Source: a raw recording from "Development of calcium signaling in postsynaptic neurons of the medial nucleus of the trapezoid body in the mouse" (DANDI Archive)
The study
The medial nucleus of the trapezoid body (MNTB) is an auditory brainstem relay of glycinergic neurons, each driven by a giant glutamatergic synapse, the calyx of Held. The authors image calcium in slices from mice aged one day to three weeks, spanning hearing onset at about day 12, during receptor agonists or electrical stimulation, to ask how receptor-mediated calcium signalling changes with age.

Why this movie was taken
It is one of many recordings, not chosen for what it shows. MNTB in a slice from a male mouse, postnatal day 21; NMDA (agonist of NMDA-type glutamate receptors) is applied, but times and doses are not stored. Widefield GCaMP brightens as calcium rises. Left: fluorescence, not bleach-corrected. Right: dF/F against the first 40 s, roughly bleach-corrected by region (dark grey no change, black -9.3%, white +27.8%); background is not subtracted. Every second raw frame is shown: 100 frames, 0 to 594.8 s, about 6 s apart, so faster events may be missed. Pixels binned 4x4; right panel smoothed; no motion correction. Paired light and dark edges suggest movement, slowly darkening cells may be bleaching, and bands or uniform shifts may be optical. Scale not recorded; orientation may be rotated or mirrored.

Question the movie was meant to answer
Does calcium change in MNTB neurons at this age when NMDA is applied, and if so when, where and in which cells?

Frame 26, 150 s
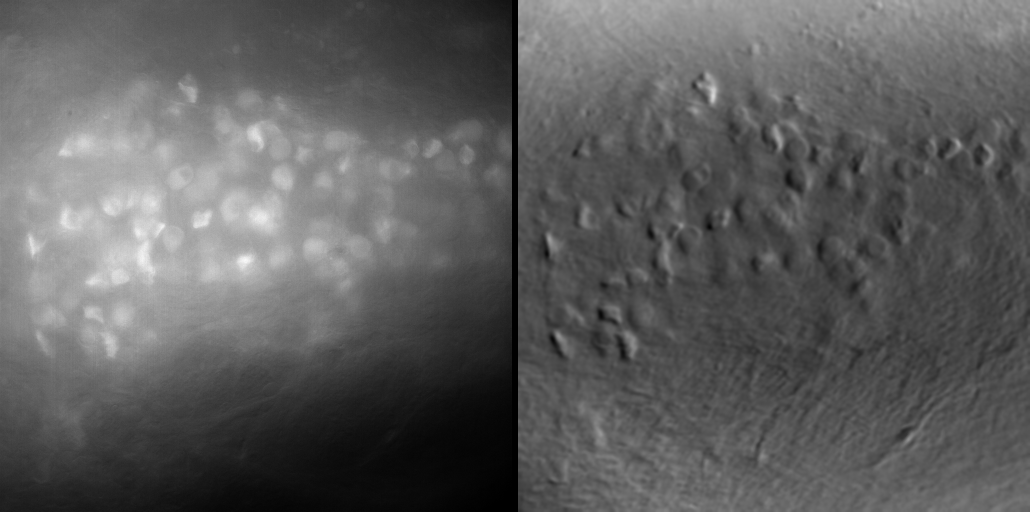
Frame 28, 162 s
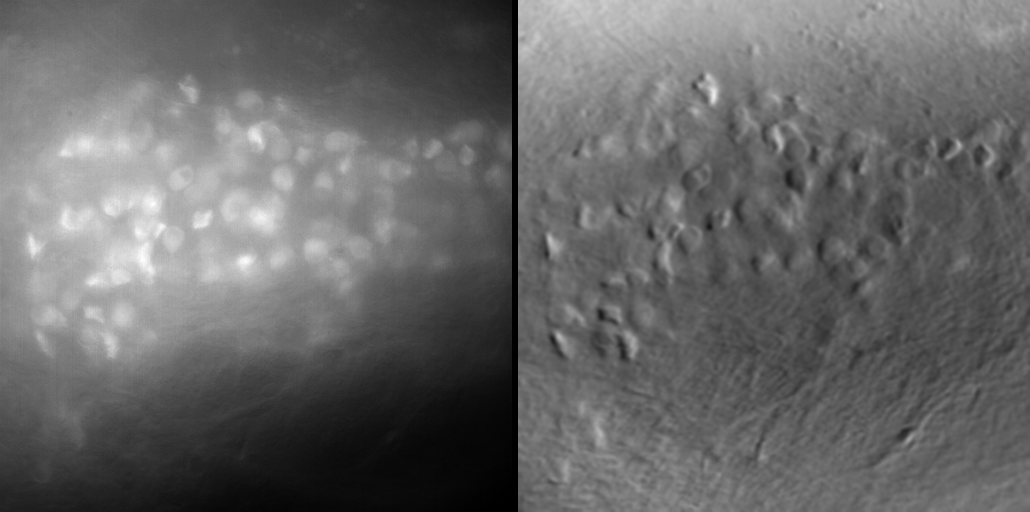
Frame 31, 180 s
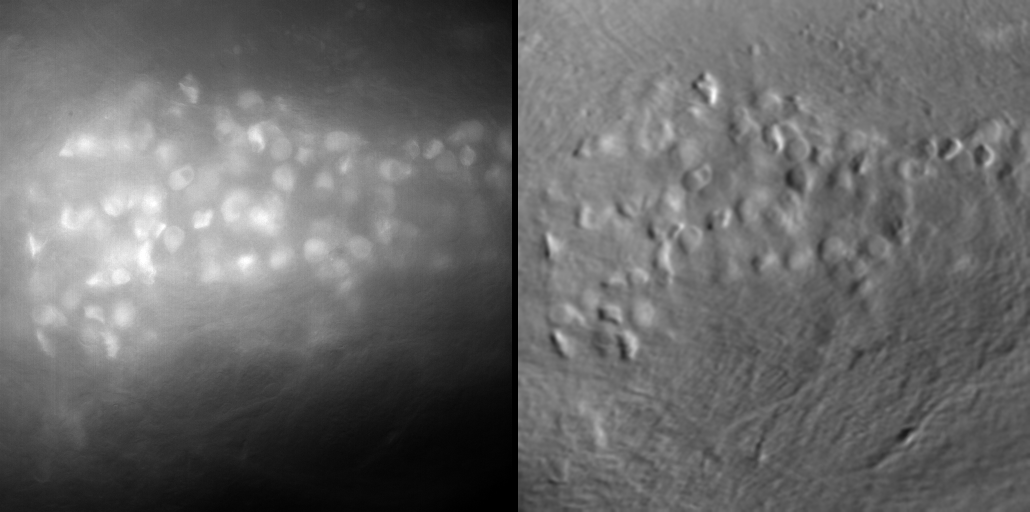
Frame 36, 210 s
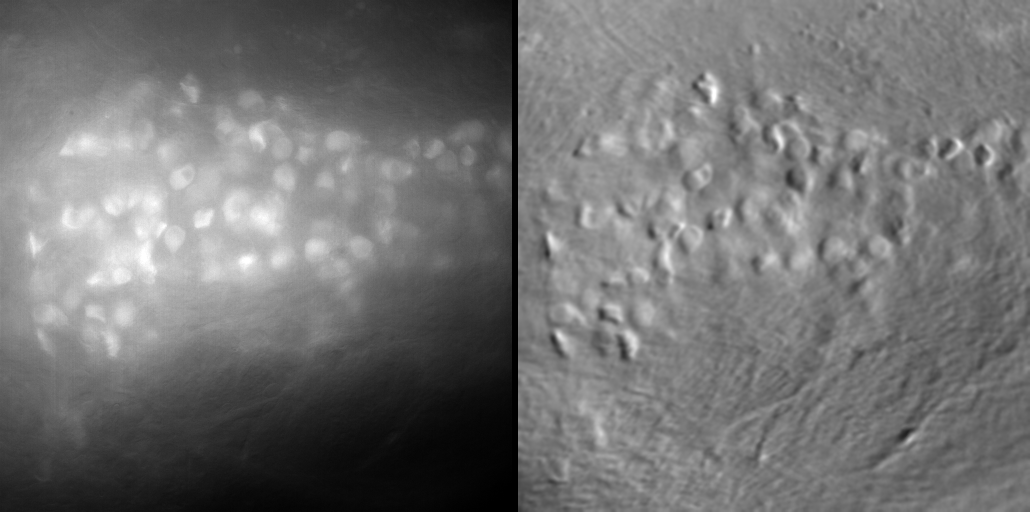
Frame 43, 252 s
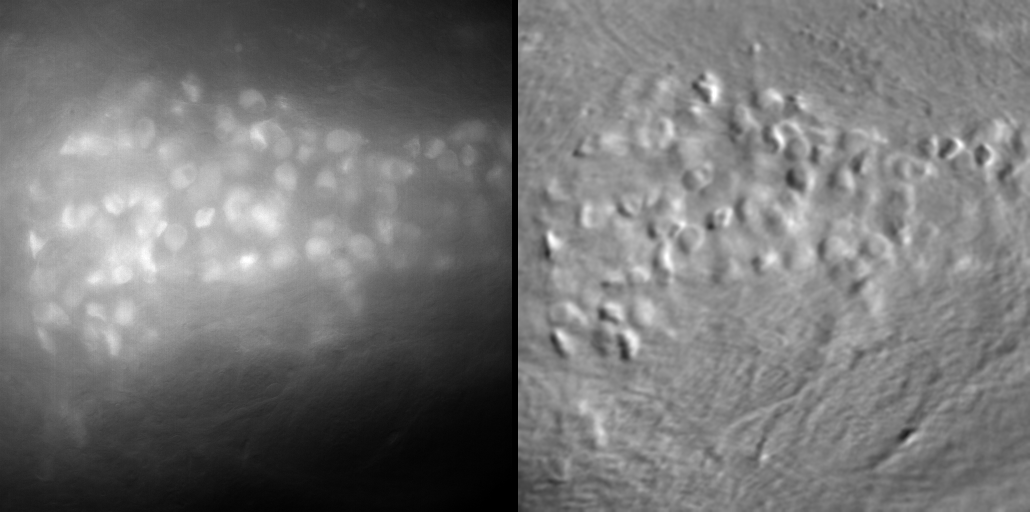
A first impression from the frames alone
Slow calcium ramp crosses the nucleus end to end and levels off without a sharp peak. Frames: after about 140 s of shared fading, raw fluorescence climbs first at the broad end. The tapering end lags by 12 to 18 s at half size and is still catching up when the broad end levels off. Established: bath NMDA can load neurons through NMDA receptors and secondary voltage-gated channels, and magnesium limits this near rest. Inference: either a drug front moves through the tissue, or sensitivity differs along the nucleus, possibly with the tonotopic axis. A regenerative wave such as spreading depolarization is less likely, because the rise is graded and has no sharp front or following trough.

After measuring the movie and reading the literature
Drug-evoked calcium rise, slightly later at one end
In one slice from a 21-day mouse, 61 of 70 measured cell bodies brightened by more than 3% during an NMDA recording, and those at the narrow end tended to reach half their rise about 10 seconds later, a weak lag whose cause (perhaps uneven drug arrival) was not tested.

The decisive tests of cause (an NMDA antagonist, vehicle, a dye, reversed flow) cannot be run on this dataset, and the one repeat test available went against a fixed gradient: none of the two other movies with a visible onset showed a significant soma lag, though one had only 17 usable cells.

What is seen is a calcium rise. In this P21 slice 61 of 70 somata rose more than 3% above their pre-rise level, median 7.1%, with soma-shaped gains. The same rough detector found rises in 34 of 34, 53 of 68 and 51 of 51 cells of three other NMDA movies, and in 0 of 38 of a further P21 slice. The P7 rise falls in a recording gap, so it says nothing about order.

The travelling ramp is only partly confirmed. Stray light enters from the upper left in the same frames and the gradient is much stronger in haze than in local contrast. After subtracting each cell's surround, the 22 right-hand cells reach half size 9.6 s after the 15 left-hand cells, with an interval from 0.3 to 15.8 s; at 10% the lag is 5.3 s, about one sampled frame. Among 48 clean cells position correlates with half time (rho 0.41), outside a simulation of simultaneous responses, and the sign holds over 27 settings. Against this, position explains at most a quarter of local variance, and sigmoid fits gave p 0.087. It is a tendency, not a clear front. Levelling off is seen in raw light, but one group peaks and sags in local contrast.

The cause is inferred. Uneven drug arrival is my first choice, at about one half. Blurred cells, possibly deeper, respond later independently of position, and chamber turnover is of similar length. But blur and scattered light could also produce part of the lag, and a shift fitting better than a stretch leaves a slow wave possible, though unlikely for a graded 7% rise. Intrinsic sensitivity along the nucleus is not excluded; orientation is unknown.

Six-second sampling limits the timing, and widefield imaging mixes depths; neither creates the rise. The source paper (PMC13679670) plots NMDA responses averaged over 8 to 12 cells and does not account for tonotopy; I found no spatial lag there. Slow drug entry into slices is already known (PMC4045546). What is new is small: a weak lag in one slice.

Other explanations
1. Optical cause of the LAG (stray light, scattered light, poorer local contrast), about 0.27. For: stray light rises in the same frames; the gradient is strong in haze (R2 0.74) and raw somata (0.54) but weak locally (0.08-0.25); blurred cells are late. Against: local lag exceeds the simultaneous simulation and survives 27 settings. It does not explain soma-shaped gains.
2. Graded cell sensitivity, perhaps tonotopic, about 0.15. For: smaller right plateau (295 vs 130 raw units). Against: baseline light is also lower there; amplitude barely predicts t50 (rho -0.19); 0 of 2 other slices; orientation unknown.
3. Spreading depolarization or other regenerative wave, about 0.05. For: a shift fits better than a stretch, and the apparent speed (roughly 250 µm in 9-10 s, near 1.6 mm/min if scale is right) is slow. Against: graded rise of about 7%, weak ordering among cells, no swelling-sized drift step or trough.
4. Drift/focus, about 0.03: the 0.32 px step at frames 26-27 is small but coincides with the rise.

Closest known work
Nearest: PMC13679670 (opened): same dataset and bath-NMDA rise; differs in averaging cells and, in passages read, reporting no lag. What is left as new is only a weak position-related lag in one slice.
PMC4045546 (opened, passages): slow, depth-dependent, variable drug equilibration in 400 µm cortex; same kind of mechanism as inferred here, but anesthetics and magnesium, over tens of minutes.
PMC5304411 (not opened): MNTB neuron size gradient; no NMDA timing in the abstract opening.
PMC9410770, PMC8094470 (not opened): spreading depolarization in slices; a regenerative event.

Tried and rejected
Corrected after checking: (a) I first called the P7 jump in rec_16244082 an exposure/illumination change. Dark-side light hardly changes (255 to 260; corner 239 to 235) while the nucleus brightens unevenly, so a calcium response during the missing time is more likely; its onset cannot be timed. (b) I first called the main movie's onset nearly simultaneous; the local 10% crossing lags 5.3 s [0.2, 11.1] and a shift beats a stretch, so that is withdrawn.
Raw regional traces as timing: rejected because of stray light. Sigmoid fits: no significant local gradient, kept as evidence against. Simultaneous-response simulations for x and sharpness: observed values fall outside both. The simulation uses pre-rise noise and does not model stray light or drift.
Not possible: washout gradient (fading and light steps dominate late frames), full-rate timing, antagonist, vehicle, dye or reversed flow.
Side result: the main movie peaks 2.4% below its initial level though 7.1% above pre-rise; scoring against the start without bleach correction would miss it. I do not know whether the authors corrected.
Could processing have produced it? One-in-two frames limits timing to about 6 s and could blur or quantise the lag; the rough bleach-corrected panel was not used. Binning cannot create the rise. Widefield projection mixes depth and neighbours and could contribute to the lag.

